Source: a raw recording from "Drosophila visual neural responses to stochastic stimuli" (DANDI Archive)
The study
The authors image neurons of the fly motion-detection circuit during visual stimulation and manipulate single cell types, for example through ion channel expression, to ask how the timing of excitatory and inhibitory inputs relates to the speed tuning of the direction-selective T4 (light-edge) and T5 (dark-edge) cells.

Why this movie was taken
It is one of many recordings comparing manipulated and control flies. By its label (T4T5_GC6f_Mi4) it is a genetic control: Mi4 driver, no manipulation. Two-photon imaging (930 nm) of the optic lobe of a living female; T4 and T5 express GCaMP6f, brighter as calcium rises. Left: fluorescence, fixed contrast. Right: dF/F against each pixel's 25th percentile in this clip, -48% (black) to +259% (white), dim pixels damped. Raw frames 1-780 of 12762, 4 averaged per frame: 195 frames, about 0.31 s apart, 0 to 59.69 s at the stated 13 Hz (the header's 3 Hz is taken as an error). Smoothed 1 px, enlarged 2x; scale not recorded; orientation may be rotated or mirrored. Stimulus identity and times are not stored. Stored frames seem motion-corrected; 30 raw frames were moved back, so black margins and jumps can occur; stripes or uniform flicker are probably stray stimulus light. Bleaching is uncorrected.

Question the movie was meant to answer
Does calcium in T4 and T5 change during the session in this control fly, and if so where and when?

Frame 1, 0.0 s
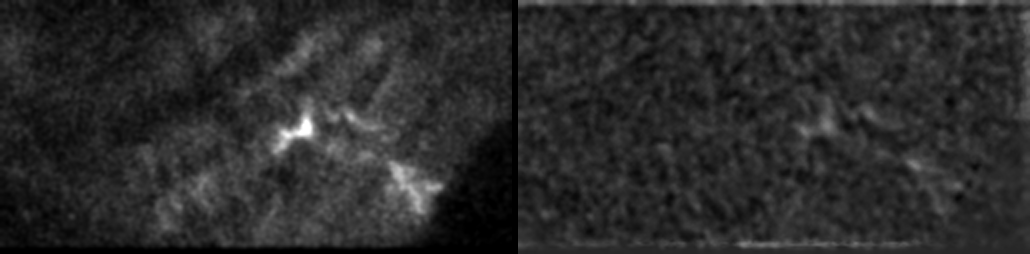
T4 and T5 compute motion direction one small patch of visual space at a time. From other work, T4 dendrites in the medulla combine fast excitation from Mi1 and Tm3 with input from Mi9 on one side of the dendrite and GABAergic Mi4 on the other. The relative timing of these inputs helps make one direction effective and sets the preferred speed. T5 does the analogous job for dark edges in the lobula, with different inputs. Both send axons to four lobula plate layers, one per cardinal direction. Depolarization opens voltage-gated calcium channels, and GCaMP6f reports the calcium with a decay of some hundreds of milliseconds. This fly carries the Mi4 driver without an effector, so Mi4 inhibition should be intact and the responses should serve as a reference.

At the start, most of the labelled neuropil sits near its resting calcium: faint, diffuse bands with dF/F close to the noise. A compact branched process, a thin wavy neurite beside it and a forked patch near the dark, unlabelled edge stand out in fluorescence and lie modestly above their own baseline, so they may be mildly active or decaying from earlier activity. Their brightness alone could reflect dense GCaMP6f expression. Individual layers, and T4 versus T5, cannot be assigned here.

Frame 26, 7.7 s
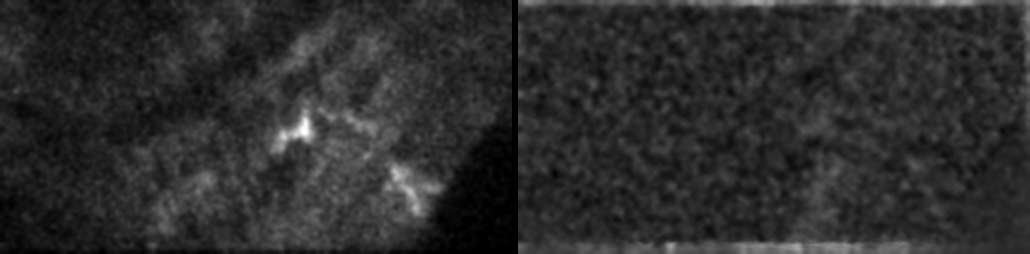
T4 and T5 stay mostly near resting calcium through these eight seconds, with no strong response in the labelled neuropil. The slight excess over baseline in the branched process, the wavy neurite and the forked patch has largely gone by 2.5 s. That is slow enough to fit calcium being cleared and GCaMP6f unbinding it, but the outlines of these structures also change between frames, so a small shift of the brain through the focal plane explains it at least as well. The branched process and forked patch remain bright while their dF/F is near zero, which favours dense GCaMP6f or steadily high resting calcium over the activity suggested at the start. A thin neurite beside the branched process and a short process across the neuropil also rise together by about 20-30% at 0.3-0.6 s and fade soon after, a weak, possible co-activation.

At 7.4-7.7 s a broad, diffuse patch of neuropil below the branched process rises by nearly 30%, well outside its own fluctuations. It could be the first calcium entry into a group of T4 or T5 terminals, but a depth change could mimic it until it is seen to recur. The bright strip along the lower border is a motion-correction effect, not calcium.

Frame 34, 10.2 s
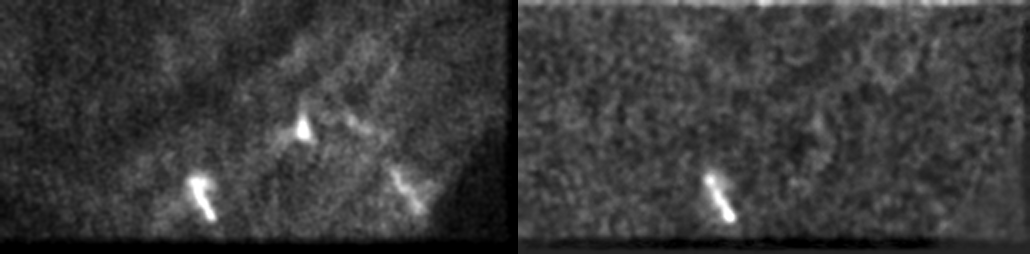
One labelled process now takes up calcium strongly, the first clear response in this clip. A thin shaft with a swollen end, in the neuropil on the far side of the branched process from the forked patch, is close to baseline at 8.6 s. Shaft and swelling both appear faintly at 8.9 s, then brighten steadily to near the top of the dF/F scale by 10.2 s. GCaMP6f rises faster than this after brief activity, so more than a second of climbing suggests continued depolarization, with calcium entering faster than it is cleared. A small patch across the neuropil climbs alongside it, by nearly 60% at 10.2 s, and may share its input.

The branched process and forked patch barely change through 9.8 s, so a focal shift is unlikely to be the main cause. Such confinement fits a few T4 or T5 neurites driven by a small patch of visual space. The diffuse patch of 7.7 s stays up through 8.3 s and fades over the next half second, about as a weak population response would. From about 8.3 s the unlabelled region brightens as well, so stray light from the display is probably rising just as these neurites become active. That makes a visual response likelier than spontaneous activity, although an off-target labelled cell is possible.

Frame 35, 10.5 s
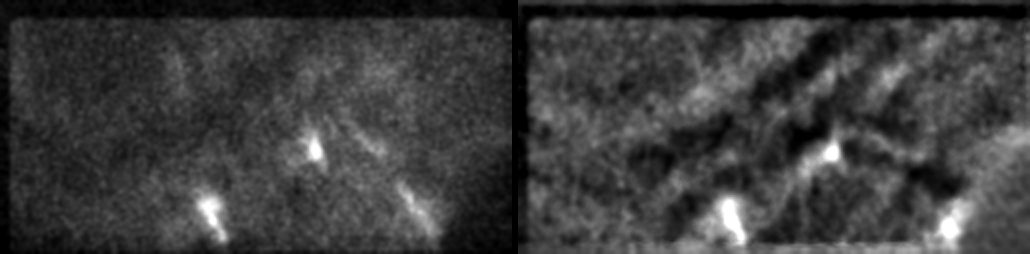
The one strongly active process still holds high calcium, and no other T4 or T5 neurite newly joins it in a way that can be read here. Its shaft and swollen end remain among the brightest structures in raw fluorescence, so the calcium load from the preceding second has not been cleared. The small patch across the neuropil that climbed with it also remains bright once the displacement is allowed for. This fits continued depolarization, or the start of a decay too slow to show within 0.3 s.

The apparent new responses in the branched process and forked patch are displacement: these structures and the active process all moved together by about the same amount, without brightening in fluorescence. Each now lies over a dimmer baseline and leaves a dark deficit where it was, which also explains the paired light and dark bands across the neuropil. The tissue may have jerked as the fly moved, or the motion correction may have misplaced this frame. Until the tissue realigns, dF/F cannot measure calcium here.

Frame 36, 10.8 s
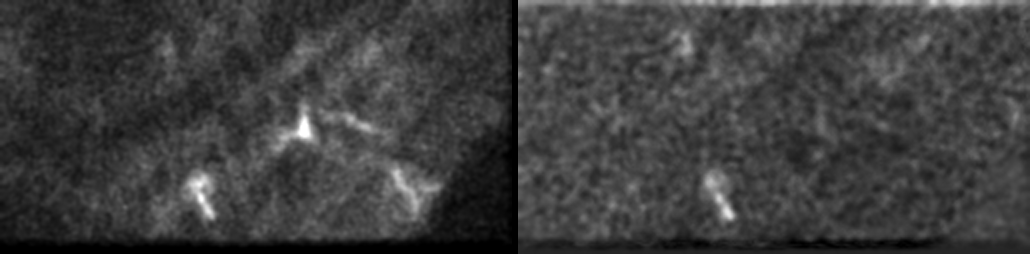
The active process is still loaded with calcium, at roughly two thirds of its level at 10.2 s. With the tissue back in register, dF/F is readable again, and the shaft and swelling remain the clearest elevation in the neuropil. Both have dropped, the swelling staying below the shaft. Influx may be easing while pumps and slow GCaMP6f unbinding set the decline, but the tissue has only just moved, so a slight change of focus could lower both parts as well.

The branched process, wavy neurite and forked patch are bright in fluorescence yet near baseline in dF/F, which confirms that their apparent responses at 10.5 s were displacement. Activity therefore remains confined, as expected if only a few neurites are driven.

The small patch of neuropil across from the active process is still about 55-60% above baseline. It has risen with that process since 9.2 s, so it is a second site of calcium entry, perhaps another branch of the same cell or a neighbour with the same input.

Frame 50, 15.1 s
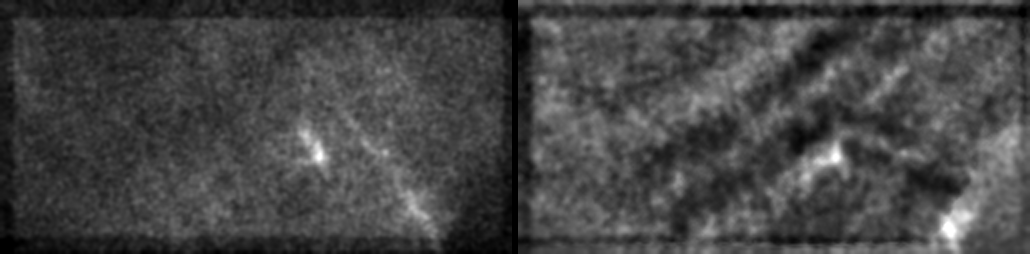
The active process ended its response and returned to rest. Its shaft and swelling were still heavily loaded at 11.4-11.7 s; about a third of that remained by 12.3 s, and by 12.9-13.2 s the process was back near baseline. Halving about every 0.4 s fits GCaMP6f decay once influx stops, so the roughly 2.5 s of high signal before it probably reflects sustained or repeated depolarization. The branched process and forked patch held steady, so the loss is calcium, not focus. The small patch across the neuropil followed the same course and was gone by 12.6 s.

At 11.1-11.7 s two further neurites rose together, a thin shaft on the near side of the branched process by about 40% and a short process at the opposite border of the neuropil by about 60%. Both were fading by 12.0 s, so they were probably driven by the same brief event.

The whole field, including the unlabelled region, lightened until about 13 s, which is added stray light rather than calcium. T4 and T5 then rested until the brain shifted, slightly at 14.5 s and strongly by 15.1 s. Familiar neurites changed shape and tissue now covers the formerly unlabelled edge, so the paired light and dark bands report movement, probably including a change of focal plane.

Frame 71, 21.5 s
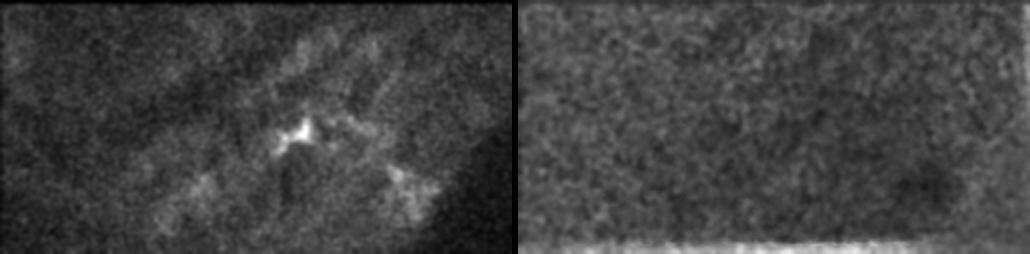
T4 and T5 show no new calcium response whenever the tissue is in register, and the process that responded around 10 s does not fire again. The stray light is now high and steady, lifting dF/F by about 50% in dim neuropil and unlabelled tissue alike. The display is therefore probably bright and nearly constant, and T4 and T5, which report moving edges, would have little to respond to. The light begins to fall after about 20.6 s.

What changes is the brain's position. It is back in register by 15.4 s, is displaced again at 16.3-16.9 s, recovers by 17.2 s, moves once more at 19.4 s and is back by 19.7 s. The displacements at 16.3 and 19.4 s bring back the straight neurite along the edge and the paired bands of 15.1 s, so the brain probably moves reversibly, perhaps when the fly contracts head or proboscis muscles.

The branched process is compact until 18.5 s and drawn out by 20.3 s, so focus is not fully restored. The forked patch looks dark against its surroundings but is not below its own baseline: the added light raises bright structures by a smaller fraction than dim ones. Its own fluorescence is also somewhat lower than at the start, through depth, bleaching or lower resting calcium.

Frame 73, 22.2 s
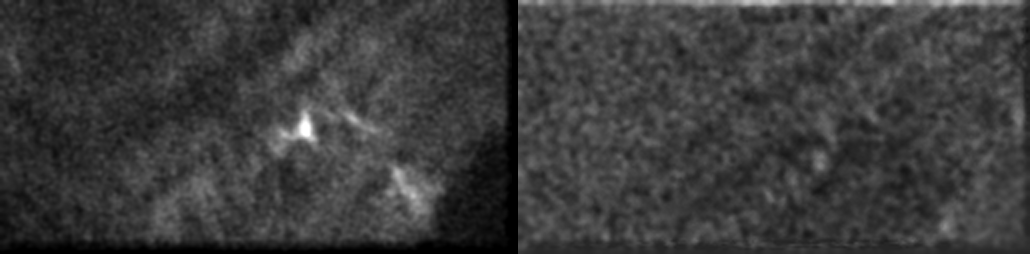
T4 and T5 remain near resting calcium, and what changes is again the brain's position, mostly its depth. Through 21.8 s the branched process stays drawn out. By 22.2 s it is compact and brighter, while the thin neurite beside it and one arm of the forked patch sharpen. All three change within about 0.3 s without a matching rise in dF/F, so the brain probably moved back toward the depth seen before 18.5 s, rather than calcium entering several neurites at once. The motion-correction margins switch sides at the same moment, which supports a real movement.

The forked patch's apparent deficit, visible at 21.5 s, shrinks with this shift but does not mark lowered calcium by itself. The patch is slightly above its own baseline; it looks dark because stray light, now falling, still lifts the dimmer tissue around it by a larger fraction.

Small, weak spots appear just beside the branched process and at the edge of the forked patch. They are probably realignment residue; local calcium entry would have to persist while the tissue holds still.

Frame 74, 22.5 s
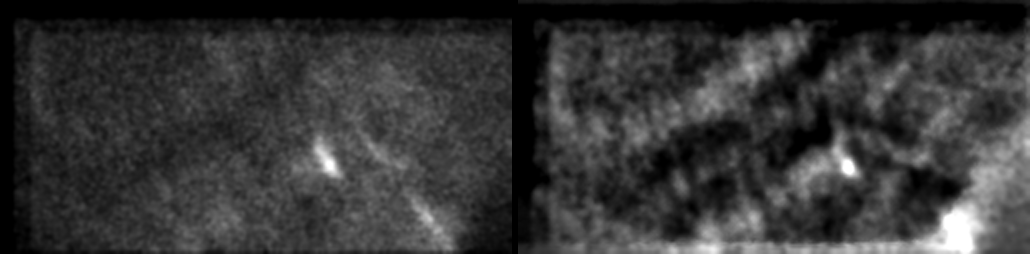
T4 and T5 show no new calcium response here. The brain has jumped again within about 0.3 s, and it carries the labelled neurites with it. The branched process, the wavy neurite and the forked patch all move the same way by similar amounts, and none brightens in fluorescence. The strong dF/F at the branched process and at the tissue edge arises because bright neurites now lie over dim or unlabelled baseline, with dark deficits where they were.

The branched process loses its side branch and the forked patch becomes a straight neurite, as at 15.1, 16.3 and 19.4 s, so focus changes too. This further visit to a similar position strengthens the case for a reversible movement, probably the fly's muscles pulling on the brain. Successive jumps have come between about one and five seconds apart, which shows no regular rhythm.

The weak spots at 22.2 s lay in the direction of this jump, so they may have been its onset. A weak response hidden under the displacement cannot be excluded, which matters because the display light is falling at this moment.

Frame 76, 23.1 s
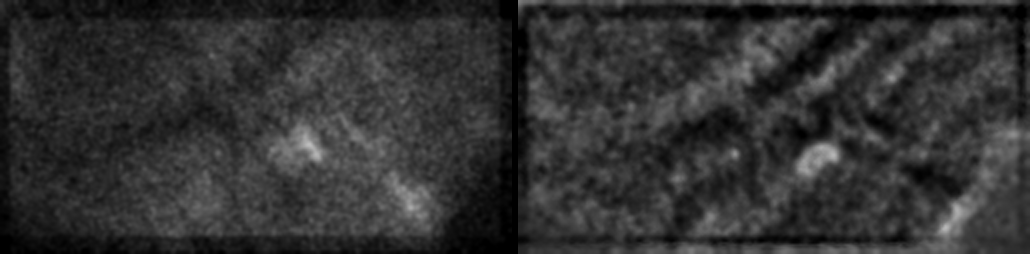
T4 and T5 show no clear calcium response here. The brain moves farther and then begins to return, and this accounts for most of the dF/F. At 22.8 s the labelled neurites shift farther toward the unlabelled edge, the branched process regains its side branch, and the wavy neurite sharpens, so depth changes as well. A bright structure also enters at the opposite corner of the field. It is probably labelled tissue that normally lies outside the view, and without a baseline its brightness cannot be read as calcium. This shape differs from that at 22.5 s, so the simple two-position movement I proposed no longer fits; the excursion has at least one further stage.

By 23.1 s that structure is gone and the edge excess has shrunk. The known neurites are dimmer and blurred, through defocus or movement during averaging. The crescent beside the branched process is therefore probably incomplete realignment, though local calcium cannot be excluded.

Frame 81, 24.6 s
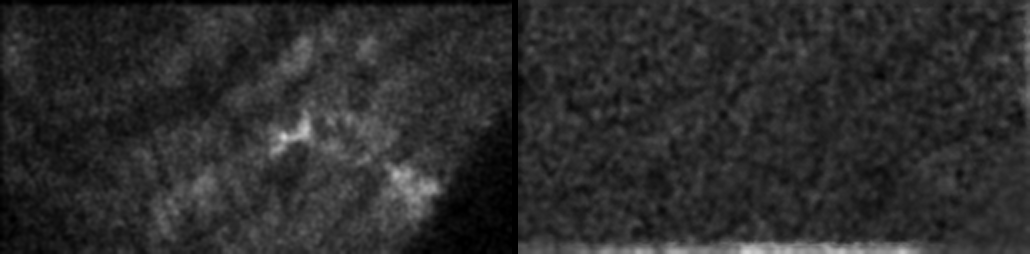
T4 and T5 are near resting calcium again, and the excursion that began at 22.5 s has left no response behind. The brain snaps back into register by 23.4 s: the branched process sharpens and brightens in fluorescence, the forked patch regains its arms, and dF/F flattens across the neuropil. The crescent beside the branched process disappears in the same 0.3 s step as the paired bands and the excess at the tissue edge. Calcium clearance and GCaMP6f decay would probably have left a trace there, so incomplete realignment now explains the crescent better than local calcium entry.

Faint traces at the branched process and forked patch at 24.0-24.3 s are gone by 24.6 s and fit small residual movements. The process that responded around 10 s stays silent. The stray light that had lifted the whole field is almost gone by 24.6 s, and no neurite visibly responds as it fades. If the screen is darkening, T5 cells viewing it are not clearly driven in this plane, although the excursion hid part of the change. The quick, nearly complete return supports a brief pull on the brain, perhaps by the fly's muscles, with no sign that the movement itself drove T4 or T5.

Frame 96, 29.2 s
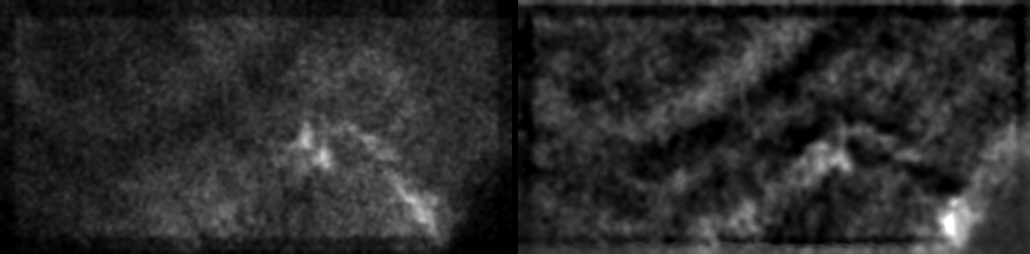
T4 and T5 stay near resting calcium for about four seconds while the brain holds still, and then the tissue jumps again. Through 28.3 s the branched process keeps its shape and its near-baseline dF/F, and the process that responded around 10 s remains silent, so whatever the fly sees here is probably not driving these cells strongly. The stray light is at its low level, which suggests a dark display.

The forked patch is the possible exception. A weak spot recurs at its tip from 25.2 to 28.3 s, and the whole patch gains about 10% in fluorescence while the branched process holds its shape. The spot lies on a bright edge, where tiny movements would show, but the slow gain is spread over the patch. It could be rising resting calcium or a gradual drift in depth.

By 29.2 s the forked patch is a straight neurite and the branched process has broken into two spots, without brightening overall. The strong excess at the tissue edge and the paired bands therefore again report displacement and a depth change. This jump comes nearly seven seconds after the last one began, which argues against a regular rhythm and fits occasional muscle contractions better.

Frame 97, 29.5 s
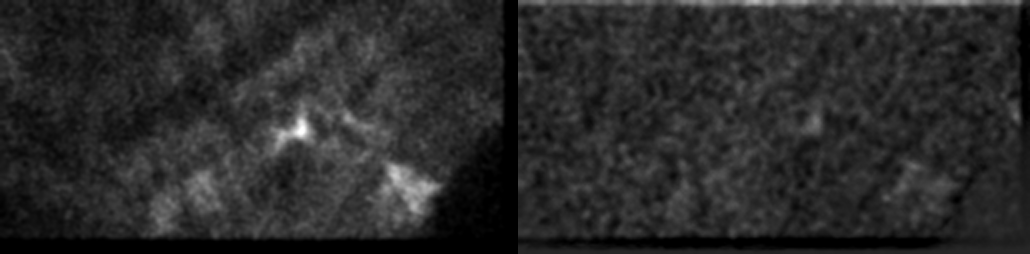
T4 and T5 are back near resting calcium, and the jump seen at 29.2 s has left no clear response. The brain returns to register within about 0.3 s: the branched process becomes a single compact structure again, the forked patch regains its broad shape, and the paired bands across the neuropil vanish. The strong excess at the tissue edge disappears in the same step, faster than GCaMP6f would normally lose such a large signal, which confirms that it was displacement. The rapid recovery again fits a brief, elastic pull on the brain, probably by the fly's muscles.

The branched process and the forked patch remain slightly above baseline, with a hint of the same in neuropil patches beyond the branched process. Similar traces followed the previous return and faded by 24.6 s, so a small remaining depth difference is likeliest. The forked patch's excess now spreads across its width rather than only its tip, so mild calcium entry is possible, but it would have to outlast the settling of the tissue.

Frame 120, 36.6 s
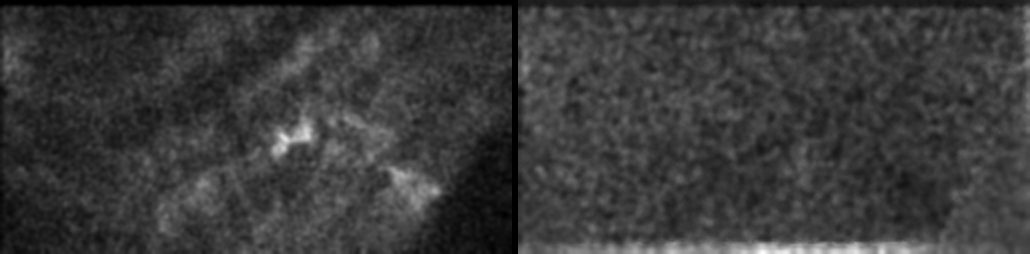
T4 or T5 neurites give a second clear calcium response in this interval, then return to rest. From 30.2 s a thin shaft and irregular swelling beside the branched process fill with calcium, together with a short process with a side branch across the neuropil at the opposite border. By 30.8 s the shaft is up by about 80% and the distant process by about 110%. The branched process and forked patch hold their positions, so this is not another jump. The first site lies between the branched process and the 10 s responder, which stays silent, so it is a different neurite. Both sites instead match the pair that rose weakly together at 11.1-11.7 s. They keep the same time course, peaking at 30.8 and 31.7 s, which points to two parts of one neuron or cells sharing input rather than coincidence.

By 32.0-32.6 s both sites are fading, while diffuse patches below the branched process and beyond the wavy neurite rise by about 25-30%. The lower patch was also raised at 7.7-8.3 s, so it is probably a weak population response. All are nearly gone by 34 s. A spot at the 10 s responder's site rises by about 25% at 34.8 s. Stray light climbs from about 33.5 s, as it did before 10 s, without a further strong response.

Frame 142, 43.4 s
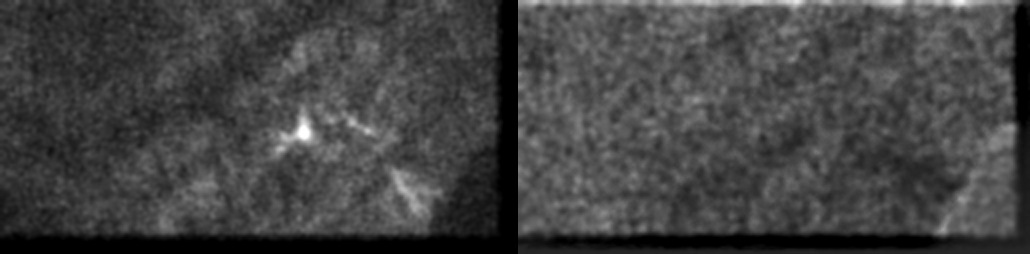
T4 and T5 stay near resting calcium for these seven seconds, and none of the sites active near 10 or 30.8 s responds again. The stray light rises until about 38 s and then stays high, lifting dim neuropil and unlabelled tissue equally, by about 55% in dF/F. That is light, not calcium. As at 13-20 s, a bright and steady display probably offers T4 and T5 few moving edges, which fits their silence.

The labelled neurites change shape instead of activity. The branched process is drawn out at 36.6-37.8 s, compact and peaked at 38.8-40.0 s, drawn out again at 41.2-42.2 s and peaked at 43.4 s. The wavy neurite is sharpest at 38.8 and 43.4 s, when the correction margins also switch sides. The brain is probably rocking gently between nearby depths; the thin excess along the tissue edge at 43.4 s is displacement.

The forked patch stays darker than its surroundings through both shapes. Part of this is arithmetic, since the added light is a small fraction of a bright structure. Its own fluorescence, with the light removed, is also about 15% lower than in the preceding dark period. Lower resting calcium, bleaching and slow drift are all possible.

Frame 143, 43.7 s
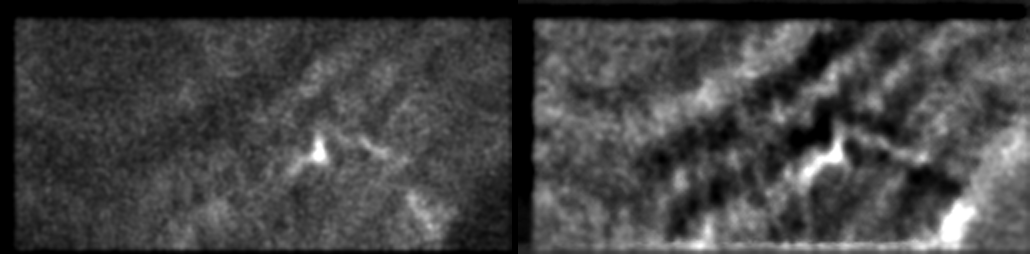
T4 and T5 show no new calcium response here; the labelled neurites have been displaced together again. The branched process, wavy neurite and forked patch all move the same way by similar amounts within about 0.3 s, and none brightens in fluorescence. The strong dF/F along the branched process and at the tissue edge therefore comes from bright neurites lying over dim or unlabelled baseline, with deficits where they were and paired bands across the neuropil.

Unlike at 15.1, 22.5 and 29.2 s, the neurites largely keep their shapes: the branched process stays compact and peaked, and the wavy neurite keeps its bend. Only the forked patch looks blunter. The shift is therefore mostly within the focal plane, closer to the one at 10.5 s. The correction margins switch sides at the same moment, so a misplaced frame could account for part or all of it, with or without a pull from the fly's muscles. A weak response beneath the displacement cannot be excluded.

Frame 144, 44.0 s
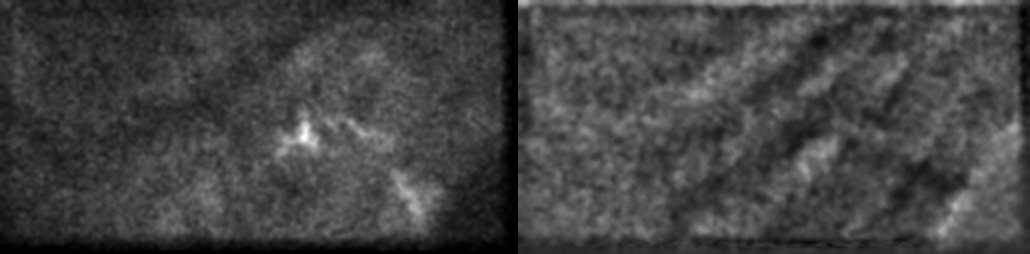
T4 and T5 are near resting calcium, and the jump at 43.7 s has mostly reversed without leaving a clear response. The branched process, wavy neurite and forked patch move back together, and the saturating excess along the tissue edge shrinks to a thin, weak strip within about 0.3 s. That is faster than GCaMP6f would normally lose such a large signal, so it was displacement.

The return is incomplete. The paired bands persist faintly with the same polarity, and the branched process now shows an extra side arm while the forked patch regains its longer shape, so depth has changed too. That favours a real, elastic movement of the brain more than I allowed at 43.7 s, although a misplaced frame may have contributed.

A small excess remains just beside the branched process, on the side toward which it had jumped. Like the crescent at 23.1 s, it is probably incomplete realignment; calcium entry would have to outlast the settling of the tissue.

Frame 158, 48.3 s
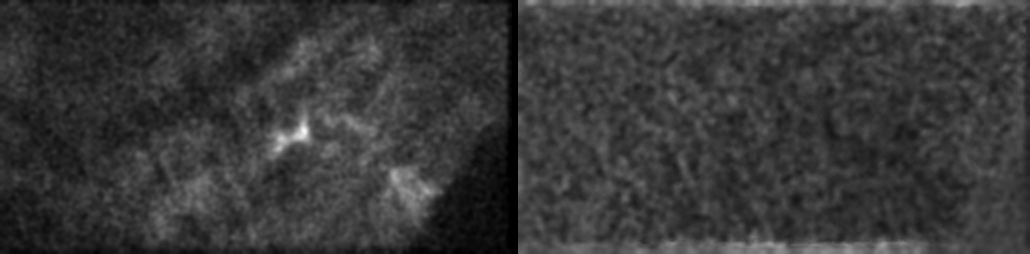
T4 and T5 settle back to near resting calcium as the brain finishes returning, and neither site active near 30.8 s clearly responds again. The small excess beside the branched process weakens by 44.6 s together with the paired bands and the edge strip, and all three are gone by 45.5 s. GCaMP6f could also decay in that time, but their shared course favours incomplete realignment over local calcium entry.

The brain keeps rocking in depth: the branched process is compact at 44.6 s, drawn out from 45.5 to 46.8 s, peaked with a sharper wavy neurite at 47.7 s, and drawn out again by 48.3 s, all without local dF/F rises. The dark look of the forked patch is still clear at 46.2 s but largely gone by 48.3 s. The stray light falls over the same two seconds, which removes much of the contrast, and the patch itself regains about 14% in fluorescence. That gain argues against bleaching alone and fits recovering resting calcium or a small movement.

At 48.3 s a faint, thin streak appears in the neuropil beyond the branched process, away from the forked patch. It could be the start of calcium entry into a neurite, but it is barely above noise and must grow.

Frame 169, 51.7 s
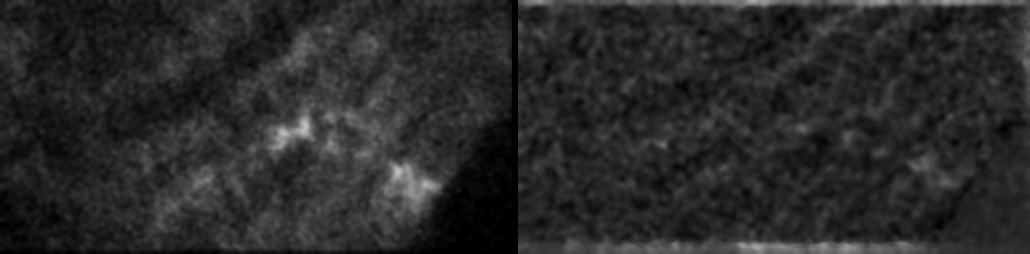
T4 and T5 remain near resting calcium, and neither site active near 30.8 s clearly responds again. The faint streak at 48.3 s is no longer distinct by 48.9 s, so it does not count as a response. The stray light falls to its low level by about 50.5 s without driving any neurite clearly. As in the earlier fall near 24 s, a darkening display does not visibly recruit T5 cells in this plane.

The branched process gives a small, local excess at its peak at 49.8 s, which spreads along it by 50.5 s. Brief calcium entry is possible, but the process is compact and peaked at this stage, the wavy neurite sharpens, the correction margins switch sides and the tissue edge also gains excess. By 51.1 s the process is drawn out and the excess is largely gone, so another rocking movement in depth explains it better.

The forked patch gains about 15% between 48.6 and 49.8 s and keeps it. At 51.7 s its inner side rises weakly while a thin deficit follows the tissue edge, which suggests a small shift away from the unlabelled region, opposite to the large jumps. That shift may explain the inner rim, but not the slower gain, which could be rising resting calcium or drift in depth.

